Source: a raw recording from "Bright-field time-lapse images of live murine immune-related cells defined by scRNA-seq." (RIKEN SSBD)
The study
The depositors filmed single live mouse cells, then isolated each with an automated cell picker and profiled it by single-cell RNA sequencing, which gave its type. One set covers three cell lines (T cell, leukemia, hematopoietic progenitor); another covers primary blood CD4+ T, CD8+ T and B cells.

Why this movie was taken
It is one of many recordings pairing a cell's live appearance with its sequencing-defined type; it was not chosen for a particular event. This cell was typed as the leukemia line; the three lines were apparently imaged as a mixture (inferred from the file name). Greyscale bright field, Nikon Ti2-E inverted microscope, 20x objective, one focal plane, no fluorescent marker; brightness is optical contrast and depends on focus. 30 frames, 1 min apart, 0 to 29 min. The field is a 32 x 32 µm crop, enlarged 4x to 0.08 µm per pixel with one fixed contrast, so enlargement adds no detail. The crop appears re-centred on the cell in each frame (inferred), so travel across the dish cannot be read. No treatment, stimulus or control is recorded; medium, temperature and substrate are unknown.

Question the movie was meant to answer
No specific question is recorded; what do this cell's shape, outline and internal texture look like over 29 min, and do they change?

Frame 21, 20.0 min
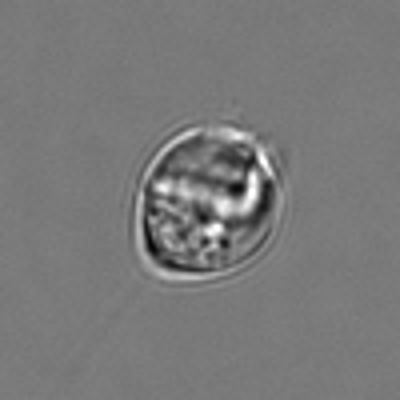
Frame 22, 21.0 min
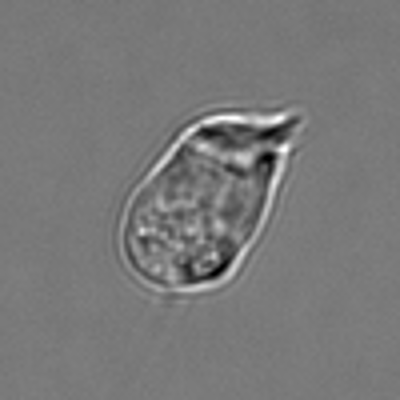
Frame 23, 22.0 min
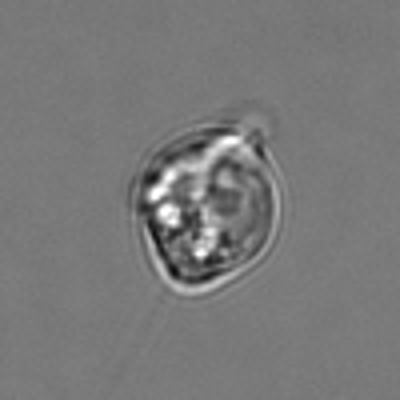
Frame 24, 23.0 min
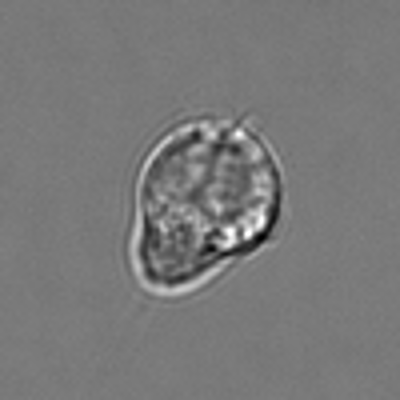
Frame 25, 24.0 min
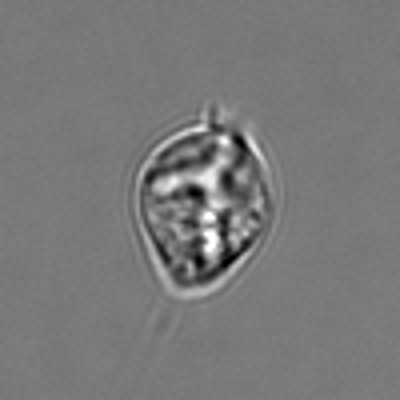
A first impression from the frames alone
Alternating front extension and rear bulge, with a compact ridged state between them: a possible see-saw cycle of about 4 min. Seen: the cell is compact with strong ridges at 20, 22 and 24 min, and compact with a flank ridge at 26 min. Between these states it extends by turns at opposite ends: ruffling-end beak (21), strand-side lobe (23), ruffling-end cone (25), strand-side lobe (27), ruffling-end projection (28-29). The notes describe each step but not the alternating order. The early lobes at 1 and 5 min are also 4 min apart. Established knowledge: contractile cortices can oscillate, with tension moving between poles. Inference: contraction may relax alternately at the two ends, pumping cytoplasm back and forth. Caveats: only about two cycles are seen. The compact state recurs every second frame, which is the sampling limit, so a faster rhythm could be aliased. At 28-29 min the pattern is mixed, with the fold projecting in both frames and a rear cap at 29 min.

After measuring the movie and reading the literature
Leukemia cell's see-saw shape cycle is not established
A restless mouse leukemia cell sometimes extends its front and sometimes bulges at its back, but when measured, the apparent four-minute see-saw between its two ends could not be told apart from irregular shape changes filmed too slowly.

The test that would settle this, seconds-scale filming with a myosin or flow read-out, cannot be run on these data. The tests that can be run do not establish a see-saw: 1 clear opposite-end swing in 1 cell, and 0 of 5 other movies convincing.

The cell is polarised: a thin strand trails from one end and ruffles, folds and spikes form at the other. Between 20 and 29 min the shapes the first reader named are there: a beak at 21, strand-side lobes at 23 and 27, a pointed top at 25, a projecting fold at 28-29, and ridges at 20, 22 and 24. I outlined the cell and measured extension towards each end. Front minus rear goes from 5.7 um at 21 min to -1.9 at 23. Then it fades: about 1 um at 25, axis-dependent at 27, and rear extension at 24 and 29 exceeds that at 27. Compactness differs clearly only at 20 versus 21 min (130 versus 160 um2). Ridge contrast zigzags, but 22% of shuffles give a zigzag that long.

Some measures lean towards the claim: lag-4 front-rear difference over the movie (p 0.03-0.27) and several uncorrected late-window values (p 0.01-0.05). They weaken when all windows are counted, period-4 phase drifts by 140 degrees, and the period scan has p=0.10. An axis-free outline test gives p=0.63 for the movie and 0.17 for the late window. It finds injected 3 um alternating lobes in 96% of full-length series but 52% of 10-frame ones, and smaller lobes less often. A large steady cycle is therefore unlikely; a brief or small one is not excluded.

Outline overlap is nearly the same at 1 and 4 min (0.795, 0.764), so shape is largely renewed between frames and a two-frame recurrence is at the sampling limit. Other leukemia cells lean weakly positive: plate13_70 p=0.036 uncorrected but without reversal at lag 2, combined z=1.43; plate16_43 has a borderline front recurrence.

Irregular amoeboid protrusion is the simplest account; its mechanism is untested. Choosing 20-29 min made the pattern look regular. Focus may alter the ridges, and the crop is re-centred, but neither would create the outlines. The nearest paper, PMC2581918, already shows 2.5-3.5 min spontaneous shape oscillation in Dictyostelium, and lymphoma lines oscillate on the spot. The record is silent. Nothing established here is new.

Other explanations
1. Noisy, quasi-periodic front extension and retraction of about 4 min without a rear counterpart: about 11%. For: lag-4 leanings in this cell and plate16_43; plate16_43 major axis period-4 p=0.04 and lag-4 p=0.04, uncorrected. Against: scan p=0.10, axis-dependent, drifting phase; axis-free tip length lag-4 is -0.18.
2. True contractile see-saw pumping cytoplasm between poles: about 4%. For: clear 21-versus-23 swing; front-rear correlation -0.14 to -0.35, partly built in by the shared inscribed-circle reference. Against: alternation not robust at 25-29 min; outline test null; no flow or myosin data.
3. Faster rhythm aliased by 1-min sampling: about 5%. For: ridge zigzag at the Nyquist limit; contraction pulses of 60-200 s known elsewhere. Against: look-elsewhere p 0.16-0.22. Not testable at this frame rate.
4. Focus or z-tilt making ridge contrast vary: may contribute to ridges and apparent footprint. Ridges look continuous with the projecting folds, but one bright-field plane cannot separate folding, thickening and focus. It would not create the 21 and 23 min outlines.

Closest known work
NEAREST: PMC2581918 (opened at matching passages): unstimulated Dictyostelium cells show elongation, rotation and oscillation patterns, periods 2.5-3.5 min, found by outline autocorrelation (n=53 per state). Same: spontaneous minute-scale re-extension. Differs: species, demonstrated period, re-extension at angles to the long axis. Left as new: nothing established; only an untested possibility of front-rear alternation in a mouse leukemia cell.
PMC8666840 (opened in part): amoeboid Dictyostelium area pseudo-periodic, median 2.0 min; an oscillatory mode spreads and contracts. Differs: labelled actin/myosin, adherent, area rather than poles.
PMC9763939 (opened in part): confined MAVER-1 and MINO lymphoma cells oscillate on one spot through protrusive activity; MEC-1 polarised with uropods. Differs: human B cells, no period in passages read.
PMC12148041 (opened in part): stochastic actomyosin waves in fly fat body cells cause elongation or rounding. Differs: cell type, in vivo, waves seen directly.
PMC8982894 (opened in part): periodic cortical waves in mouse blastomeres, 80-150 s; pulsed contractions 60-200 s. Differs: embryo cells, travelling waves.
PMC7153896 (opened in part): pole-to-pole migration on microlanes, reversal about 100 min. Differs: far slower, patterned confinement.

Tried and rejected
Repeated frames: none. Axis choice: five axes, two cones; 27 min flips sign. Ridge period-2 p=0.02: not significant over all windows. Rear and solidity lag-2: p=0.10 and 0.27 over all windows. Front period-4 at 0-19 min, p=0.02: not corrected for the many tests, and its phase drifts. Overlap by lag: no meaningful 2- or 4-min rebound. Tip length: no period. Axis-free outline see-saw with injected positive control, all six movies: not established. plate13_70 ridge autocorrelation is positive at lags 1, 2 and 4 (p 0.02-0.03), which is slow persistence rather than a cycle. Ridge-footprint link: absent in the other three leukemia cells (-0.05, -0.03, -0.24) and the T cell (+0.32, p=0.08), present in the progenitor (-0.51, p=0.004). Re-centred crops remove travel but measurements are body-relative. Enlargement and halos make segmentation slightly loose; no averaging or projection was applied, and excerpting to 20-29 min is what makes the pattern look regular.

